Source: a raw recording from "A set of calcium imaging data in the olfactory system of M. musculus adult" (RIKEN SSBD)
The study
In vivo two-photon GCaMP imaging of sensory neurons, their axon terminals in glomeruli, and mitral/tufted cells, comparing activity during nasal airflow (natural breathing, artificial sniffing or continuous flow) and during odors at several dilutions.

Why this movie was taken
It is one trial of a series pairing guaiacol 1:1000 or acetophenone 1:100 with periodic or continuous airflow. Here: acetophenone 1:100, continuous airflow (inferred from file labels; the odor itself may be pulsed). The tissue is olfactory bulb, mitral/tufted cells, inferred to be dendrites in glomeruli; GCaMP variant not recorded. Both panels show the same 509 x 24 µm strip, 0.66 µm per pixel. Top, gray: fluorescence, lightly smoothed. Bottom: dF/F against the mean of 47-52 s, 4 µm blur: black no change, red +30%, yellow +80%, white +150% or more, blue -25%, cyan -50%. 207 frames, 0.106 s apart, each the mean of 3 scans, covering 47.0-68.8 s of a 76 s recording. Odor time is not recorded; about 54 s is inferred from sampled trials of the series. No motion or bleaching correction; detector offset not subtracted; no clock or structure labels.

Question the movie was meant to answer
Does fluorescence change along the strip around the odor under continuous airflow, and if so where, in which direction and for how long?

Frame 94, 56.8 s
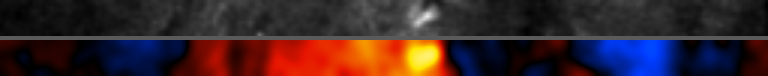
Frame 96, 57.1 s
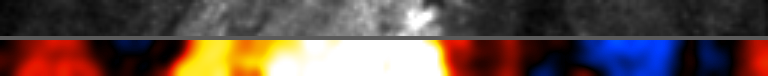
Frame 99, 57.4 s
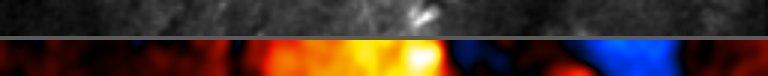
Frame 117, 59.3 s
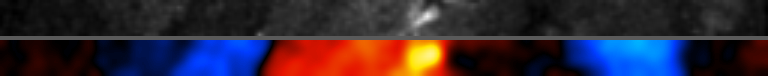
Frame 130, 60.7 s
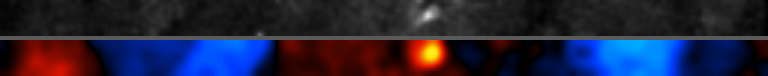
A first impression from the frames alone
Depression outlasts the odor response by 8 s or more, and in the dimmer glomerulus the spontaneous flicker also disappears. Seen: the two tufts with the clearest pre-odor fluctuations (about 10-13%) are the two that stay about 25-35% below their means. The dimmer one then holds a nearly flat -25 to -28% for several seconds, without its earlier rises. Inference: the loss of both mean level and flicker looks like removal of ongoing drive, such as tonic sensory release under airflow, more than an offset on top of continued input. If so, tonic activity supplied at least a quarter of resting fluorescence, and more if detector offset is present. Strong shunting inhibition or intrinsic hyperpolarization could also erase flicker.

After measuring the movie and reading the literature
Strong odor silences two glomeruli's idling activity afterwards
In three of three trials of one odor in one mouse, two odor-driven spots in the smell-processing brain area fell below their resting brightness for ten seconds or more and lost most of their normal flicker, while nearby spots kept theirs in whole or large part.

What would prove the mechanism cannot be run here: no image of sensory terminals or glutamate, no GABA blockers, no frames up to 76 s, and one strip, presumably one animal.

The observation itself holds. Acetophenone drives two tufts of mitral/tufted dendrites, dim A and bright B, which drop below their resting fluorescence at 58.1 and 56.5 s while pulses still excite the tuft between them. In all six tuft-trials (two tufts, three trials) they stay low for ten seconds or more; only B in the periodic trial recovers before the end. The fall is about 30-36% as displayed in the main movie, and 55-62% from display black; the true value depends on an unknown detector offset.

Flicker falls more than level in 42 of 42 sub-blocks: 7- to 10-fold in A and 4- to 11-fold in B, after correcting a filter leak in my first analysis. Re-adding flicker of kept fractional size to the depressed frames, through the display encoding, is easily detected, and even a quarter of it exceeds what is seen in the main movie. The frames are means of three scans, lightly smoothed, with 8-bit gamma display; this is the same before and after, so it could blunt flicker but not remove it only in these tufts. B in movie 50 is the weakest case, and B's flicker partly returns in all three trials.

In movie 51, where air comes in puffs, A and B lose about 95% of their puff-locked signal while L keeps its own. So airflow continued and these tufts stopped showing it. Rr, though, loses about 40%, and B under periodic guaiacol about 70% with only a small level fall: locking can weaken without collapse.

I favor temporary failure of sensory input, at about 60%. The best evidence is that B's summed calcium rise is similar for both odors, yet acetophenone leaves it 55-62% down and guaiacol 17-21%; what differs is that B stops answering pulses only under acetophenone. That speaks against output-driven self-inhibition. Lasting dendritic inhibition is not excluded, and a steep indicator may hide residual input. B's fallback at 68 s in continuous flow is unexplained.

The reader's view is thus partly supported: lost drive fits better than an offset on continued input, but 'tonic sensory release' is unproven, and nerve block in rats left spontaneous firing unchanged (PMC3166066). Nearest is PMC8059884, where M/T suppression comes with reduced glutamate. What I did not find in print is the after-odor joint loss; the source paper, not found, may plot it.

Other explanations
1. Lasting inhibition or shunting of the dendrites recruited by odor (about 22%). For: would erase level and flicker; partial loss of locking in Rr and in guaiacol-B shows weaker suppression exists. Against: L and R keep their flicker; falls differ by tuft and odor. Not excluded.

2. Intrinsic afterhyperpolarization or output-driven self-inhibition (about 7%). Against: depth does not follow integrated calcium; AHP components discussed in PMC4463813 last milliseconds to hundreds of milliseconds. Slow currents not excluded.

3. Indicator threshold as main cause of flicker loss (about 8%; likelier as contributor). A steep GCaMP could hide small residual input at low calcium. Not testable here, so 'flicker mostly gone' is not 'input gone'.

4. Movement, bleaching, hemodynamics, display (about 3%). Against: shift at most 0.4 µm; neighbours stable; odor-specific; B reverses; injection recovered.

5. Airflow interrupted after odor: excluded in movie 51, where L stays locked. In the continuous trials airflow is inferred from the label only.

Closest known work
NEAREST, PMC8059884 (opened): dual glutamate and calcium imaging of M/T cells; suppressive calcium nearly always comes with lower glutamate, with OSN adaptation, receptor-level inhibition or lost tufted-cell drive as possible causes; higher concentration gives slightly more adaptation and much less inhalation coupling. Left as new: the after-odor measurement, i.e. joint loss of resting level, flicker and air-locked signal outlasting the odor in particular tufts. That paper scores suppression to 0.5 s after odor; only passages were read.

PMC4585128 (opened): 30 s odor lowers later M/T glomerular responses for minutes, attributed to OSN adaptation. Measures response size, not resting level or flicker.

PMC3166066 (opened): olfactory nerve lidocaine leaves spontaneous bulb firing unchanged. Conflicts with a simple tonic sensory drive; rat, units, freely breathing.

PMC3027679 (opened): cites earlier work that mitral cells fire continuously under continuous nasal airflow. Consistent with tonic airflow drive.

PMC5719977 (opened): mitral cells adapt to continuous odor; no post-odor flicker in passages read.

PMC6597857 (opened): inhalation-linked suppression is rare and its detection depends on baseline activity.

PMC7335155 and PMC6397952, opened: antagonism in OSNs, and concentration-change coding; not this.

Lecoq et al. 2009, peripheral adaptation at high concentration: cited in PMC8059884, not found, not opened; a lead only.

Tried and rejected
My own first pre-odor flicker values and 'eleven- and sevenfold' falls: replaced, since the filter window touched odor onset. Corrected falls are 7- to 10-fold in A and 4- to 11-fold in B.
My first claim that neighbours keep their locking: narrowed to L (and R, weakly locked, which rises); Rr loses about 40%.
My first claim that B returns 'abruptly': rejected, it takes about 3 s.
Pixel noise or shot noise: rejected by interleaved halves.
8-bit gamma display hiding flicker: rejected by injection.
Equal fractional flicker on a lower level: rejected for A and B, weakest for B in movie 50.
Motion: rejected.
Generic post-odor effect of equal size in every driven tuft: rejected; in movie 51 C and S stay above baseline and strongly pulsed.
'At least a quarter of resting fluorescence is tonic': arithmetic holds if the pedestal is offset; 'sensory' is inference.

